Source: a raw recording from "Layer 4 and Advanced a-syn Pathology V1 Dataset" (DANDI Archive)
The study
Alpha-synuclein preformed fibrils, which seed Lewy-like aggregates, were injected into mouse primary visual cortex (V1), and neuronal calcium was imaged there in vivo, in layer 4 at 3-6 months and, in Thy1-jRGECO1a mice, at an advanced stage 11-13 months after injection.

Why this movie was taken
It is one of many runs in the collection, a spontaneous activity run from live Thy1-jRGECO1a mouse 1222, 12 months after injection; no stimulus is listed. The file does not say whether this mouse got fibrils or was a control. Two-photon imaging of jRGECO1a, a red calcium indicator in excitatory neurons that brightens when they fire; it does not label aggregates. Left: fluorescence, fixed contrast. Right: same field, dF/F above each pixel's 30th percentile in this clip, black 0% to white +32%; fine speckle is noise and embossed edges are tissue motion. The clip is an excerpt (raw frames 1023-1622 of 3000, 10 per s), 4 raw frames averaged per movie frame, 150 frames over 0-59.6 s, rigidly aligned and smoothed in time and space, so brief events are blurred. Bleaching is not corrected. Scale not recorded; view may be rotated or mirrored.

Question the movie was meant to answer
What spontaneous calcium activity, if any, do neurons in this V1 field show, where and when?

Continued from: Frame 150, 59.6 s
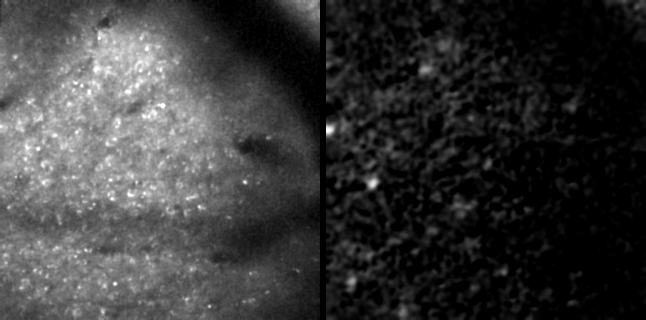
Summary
Excitatory V1 neurons admit calcium through voltage-gated channels when they spike. jRGECO1a reports this as a somatic brightening that fades as calcium is cleared, with a half-decay of about 0.11-0.18 s in V1 of Thy1-jRGECO1a mice (PMC6181368). The network stayed mostly sparse for 60 s, with small, changing groups of neurons active between near-silent spells (2.4, 10.0, 24.4 and 52.0 s). Its broadest coordinated burst began by 20.8 s and peaked near 21.6 s, on both sides of the dark band. It was breaking up by 22.0 s, with later neurons joining as others faded, and had gone by 24.4 s. Scattered groups followed, for example at 34.4-34.8, 37.2-37.6 and 43.2-44.0 s. The upper-left edge neuron was active repeatedly, staying strong from 37.2 to 40.8 s. Two left-hand cells were active as the clip ended. Near-simultaneous onsets fit shared recurrent, thalamic or state-linked input, but none was measured. Diffuse rises of up to 7-9% tended to coincide with more active cells, while compact bright spots kept their contrast. Neither overall brightness nor focus explains that well, so neuropil activity is the likeliest source, as in V1 imaging where neuropil fluctuates coherently over at least 200 µm (PMC5519560).

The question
The movie answers it partly. Spontaneous activity is present: individual somata brighten typically for about a second and at most about four, scattered across the labelled tissue above, within and below the dark band. The clearest examples are the burst at 21.2-21.6 s, the left-hand and in-band cells at 34.8 s, and the upper-left edge neuron at 37.2-40.8 s, which outlasted background changes. No travelling wave is visible, although averaging could hide rapid spread. Weaker signals near 12.8 and 57.6-58.4 s are less certain because the tissue moved by half a pixel or more around then. Spike counts and precise timing cannot be recovered, and the clip cannot show whether alpha-synuclein pathology affected activity.

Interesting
First, the upper-left edge neuron is the most active cell found, raised in about 40% of the clip in some ten episodes: at 0.0, 12-14, 21-23, 25-27, 37-41, 48, 54 and 57 s among others. It could be intrinsically excitable or strongly driven; I am confident of the repetition, not the cause. Tracking it across the full run with motion correction, then recording it by targeted patch clamp, would test this.

Second, the neurons that burst together at 21.6 s later fire without most of their partners: of sixteen strong members, no more than seven are active together again. This suggests loose coupling. Confidence is low from one broad event. Pairwise correlations against time-shuffled data, with pupil and running records, would separate coupling from shared state.

Third, several compact bright spots, including one below the right-hand vessel gap, persist in the raw fluorescence and rise no more than about 6% above their surroundings. They are less than half as wide as the firing somata, which makes whole silent neurons unlikely. jRGECO1a accumulates in lysosomes in these mouse lines (PMC6181368), so that is the likeliest identity, though age-related autofluorescence is possible. I am confident of their persistence, moderately of this reading. Spectral imaging and lysosomal or alpha-synuclein staining could distinguish these.

